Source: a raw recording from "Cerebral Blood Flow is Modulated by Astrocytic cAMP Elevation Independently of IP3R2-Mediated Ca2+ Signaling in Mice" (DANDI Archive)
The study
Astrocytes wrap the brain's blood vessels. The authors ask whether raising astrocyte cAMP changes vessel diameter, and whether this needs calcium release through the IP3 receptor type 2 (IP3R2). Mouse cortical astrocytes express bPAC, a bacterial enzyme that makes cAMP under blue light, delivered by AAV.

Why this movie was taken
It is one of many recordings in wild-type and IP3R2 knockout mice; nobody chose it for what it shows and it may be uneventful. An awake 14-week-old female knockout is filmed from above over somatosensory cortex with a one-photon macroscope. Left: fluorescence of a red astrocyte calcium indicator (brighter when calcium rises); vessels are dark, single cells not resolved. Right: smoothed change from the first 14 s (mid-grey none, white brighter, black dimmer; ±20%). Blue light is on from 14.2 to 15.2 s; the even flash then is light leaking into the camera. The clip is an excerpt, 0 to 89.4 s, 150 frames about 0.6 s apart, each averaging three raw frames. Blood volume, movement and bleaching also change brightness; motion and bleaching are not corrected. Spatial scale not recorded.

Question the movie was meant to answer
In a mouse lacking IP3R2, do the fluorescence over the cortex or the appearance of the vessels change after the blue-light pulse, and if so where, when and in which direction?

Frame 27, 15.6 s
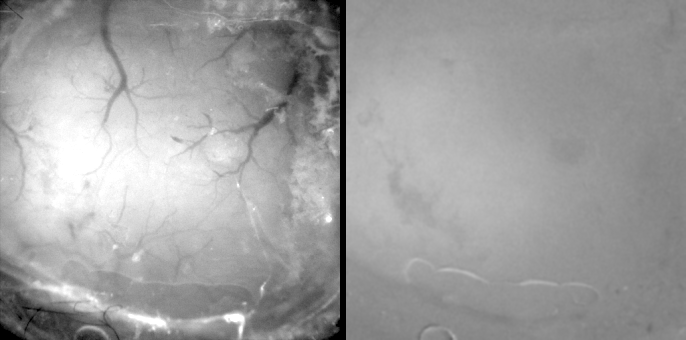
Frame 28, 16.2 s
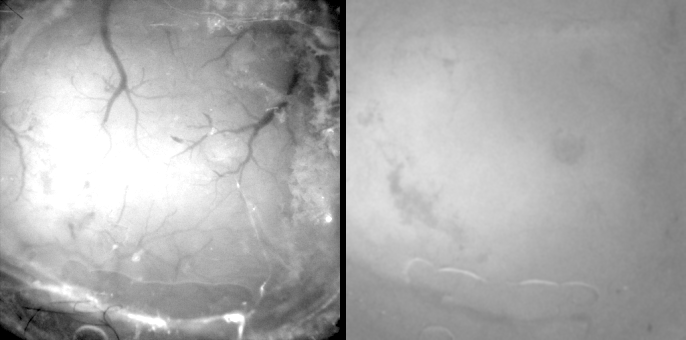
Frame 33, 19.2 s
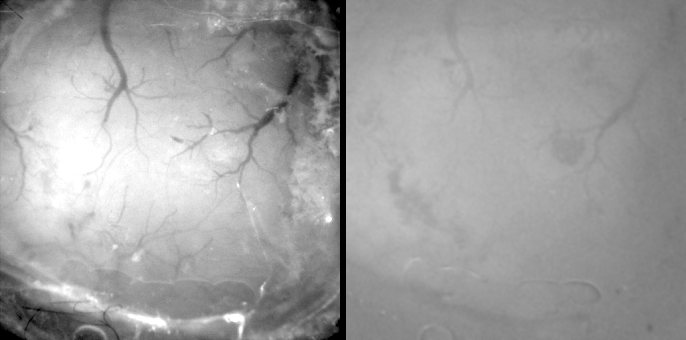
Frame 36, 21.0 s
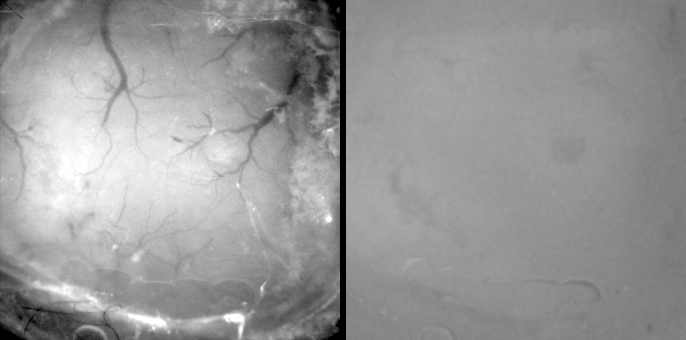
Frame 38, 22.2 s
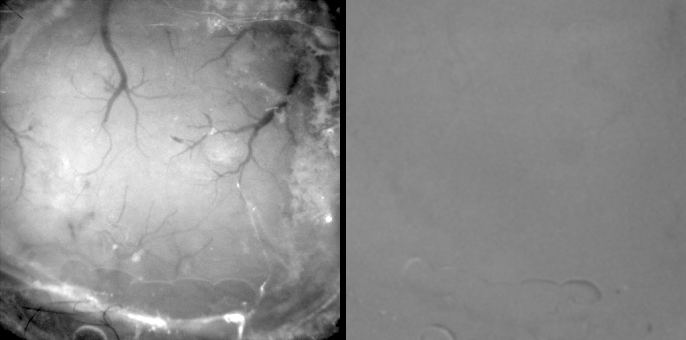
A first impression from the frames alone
Astrocyte indicator keeps rising after the light is off in a mouse lacking IP3R2. Seen: the signal is about 8% above baseline at 15.6 s, about 13% at 16.2 s, near 15% at 16.8-17.4 s, and back near baseline by 22.2 s. Leaked light ended at 15.2 s and cannot grow afterwards. Known: IP3R2 is the main astrocyte calcium release route and is absent here. Inference: calcium entry, other stores, or an indirect drive such as noradrenaline released by arousal could raise astrocyte calcium. Slow indicator photochemistry is not excluded. A smooth rise and fall peaking about 2 s after the pulse fits calcium better than a step that only decays.

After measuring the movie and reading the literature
Astrocyte indicator peaks after light in IP3R2 knockouts
In all four recordings from three mice lacking the main astrocyte calcium-release channel, a one-second blue flash meant to raise cAMP was followed by a mostly local brightening of a red calcium indicator that kept growing for one to two seconds after the light went off, but with no mouse lacking the light-driven enzyme to compare, neither calcium nor cAMP is proven as the cause.

The decisive control, an animal with the red indicator but no bPAC, was not among the movies, so what follows establishes a signal and not its cause.

In this IP3R2 knockout, cortical fluorescence goes on rising after the blue pulse: 5.2% above baseline at 15.6 s, 10.1% at 17.4 s, 0.9% at 22.2 s; the brightest tissue goes from 9 to 16%. The reader's numbers hold. The centre lies below the large trunk, and the whole window responds weakly. Of 100 image blocks, 99 rise.

Leaked light has a different, even map. Motion is at most 0.05 pixel. Unsaturated pixels of the left panel give the same course, and averaging three raw frames does not turn a decay into a rise.

A peak at 16.8-17.4 s appears in 4 of 4 knockout movies (3 subject ids) and in the 1 wild type. The window-mean rise after the light exceeds all 112 quiet windows in 4 of 4 knockout movies, narrowly in two; the wild type passes only after the periphery is subtracted. A startle recording has no 2 s value above 0.96%.

Three readings compete. Calcium entering by an IP3R2-independent route, triggered by bPAC, fits the delayed peak and the 2.4 s half-decay in three of four knockout movies; I give it 45%. Indicator photochemistry, 30%, is supported by the 45-59% of the peak already present in the first light-free knockout frame, by occurrence in both genotypes, and by a smaller response where the indicator is dimmer. Against it, published photoactivation of R-GECO1 falls with half-lives under 1 s rather than growing. A mixture, with a fast photochemical part and a slower calcium part, is quite possible. Arousal, 15%, is a rival because the same laboratory found LED responses in opsin-free mice; the pulse response is more focal than later events in 4 of 4 knockout movies and than startle in this subject, although later events in knockouts share much of its map (r 0.69-0.95).

Seen: a delayed, mostly local brightening. Untested: calcium, cAMP and the route.

The nearest papers I opened are R-GECO1 photoactivation (PMC3586699) and residual calcium events in Itpr2-/- astrocytes (PMC12293227). What would be new is the light-locked, population-wide event, if it is calcium. The source paper could not be retrieved but by its title and design probably plots this response, so interest is low. The same pulse in knockouts without bPAC, at 5 Hz, would decide.

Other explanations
1. Blue-light photochemistry of the indicator as the main cause: about 30%; as a contributor to the early part, more likely. For: mApple-based red indicators brighten without calcium after blue light; 45-59% of the KO peak is there in the first light-free frame; one spatial profile from frame 27 to 30 (r 0.96-0.99); seen in WT and KO alike; the smaller 103 response goes with dimmer baseline (raw 4356 vs 5724) at equal leak (793 vs 784), as a constant fractional change over a raw background near 3970 would give (my calculation). Against: published photoactivation half-lives are 0.56-0.94 s and decay from light-off; simulated decays stay monotonic after frame averaging, whereas the signal roughly doubles. A multi-state reaction in vivo is not excluded.
2. Arousal by the visible LED: about 15%. For: the same laboratory ascribed LED-evoked dilation in opsin-free awake controls to visual sensing and startle-related activity; a weak response covers the whole window. Against: pulse ratio 7.5 in KO 103 versus 0.3-2.2 for six startle times in the same subject, startle mean about 0.6% with 0.2-0.3% afterwards versus 3.9%. Startle times are inferred from a 60 s periodicity; baseline brightness differs (3789 vs 4356), and an LED may arouse more than the startle stimulus.
3. Blood volume, motion, residual light: about 5%. Vessel and ring brighten equally in main (8.5 vs 8.7%), no shift; 084 has up to 2 px shift, so its vessel data are unusable. Vessel contrast in main rose 6.7% at 19.2 s and fell 6.1% at 35 s; small vascular changes cannot be excluded. Slow dimming of 2-4% is bleaching or blood volume.
Remainder about 5% unknown.

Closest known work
Nearest artefact: PMC3586699 (opened passages), blue-light photoactivation of R-GECO1, half-lives 0.56-0.94 s. Same stimulus kind; there the signal decays at once, here it peaks 1.6-2.2 s after light-off.
Nearest biology: PMC12293227 (opened passages), small sporadic calcium transients persist in Itpr2-/- astrocytes in vivo. Same IP3R2-independence; what would be new here is a light-locked, population-wide event, if it is calcium.
PMC12554215 (opened passages): red-light adenylyl cyclase in cortical astrocytes; potentiation persists in IP3R2 knockouts. Same manipulation class; no astrocyte calcium trace in the passages read.
PMC10487464 (opened passages): same group; opsin-free awake mice dilate to an LED. Vessels, not calcium.
PMC5290324 (opened passages): blue light dilates vessels in naive mice with no astrocyte calcium rise, green indicator.
PMC4846379, PMC13167472, PMC11095934 (opened passages): photoswitching of jRGECO1a, RCaMP3, RdLight1; jRCaMP1a/b do not switch. Our indicator is unnamed.
PMC13355343 (opened passages): beta-receptor cAMP without calcium, opposite direction.
PMC6981284 and PMC5544736 (opened passages): astrocyte noradrenaline signals; bPAC with a red cAMP probe in HeLa cells.

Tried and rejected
Leak, saturation, temporal smearing and frame averaging as the source; motion; vessel-localised change; chance event (4 of 4 other pulse movies time-locked). The 103 versus 101 amplitude difference as evidence against photochemistry: rejected, dimmer indicator can explain it. Focality as proof of a light-local event: weakened, since later KO events share the map. A late IP3R2-dependent phase from the WT movie: weakened by a small bump in KO 103. First startle script failed on an index and was rerun with registration.

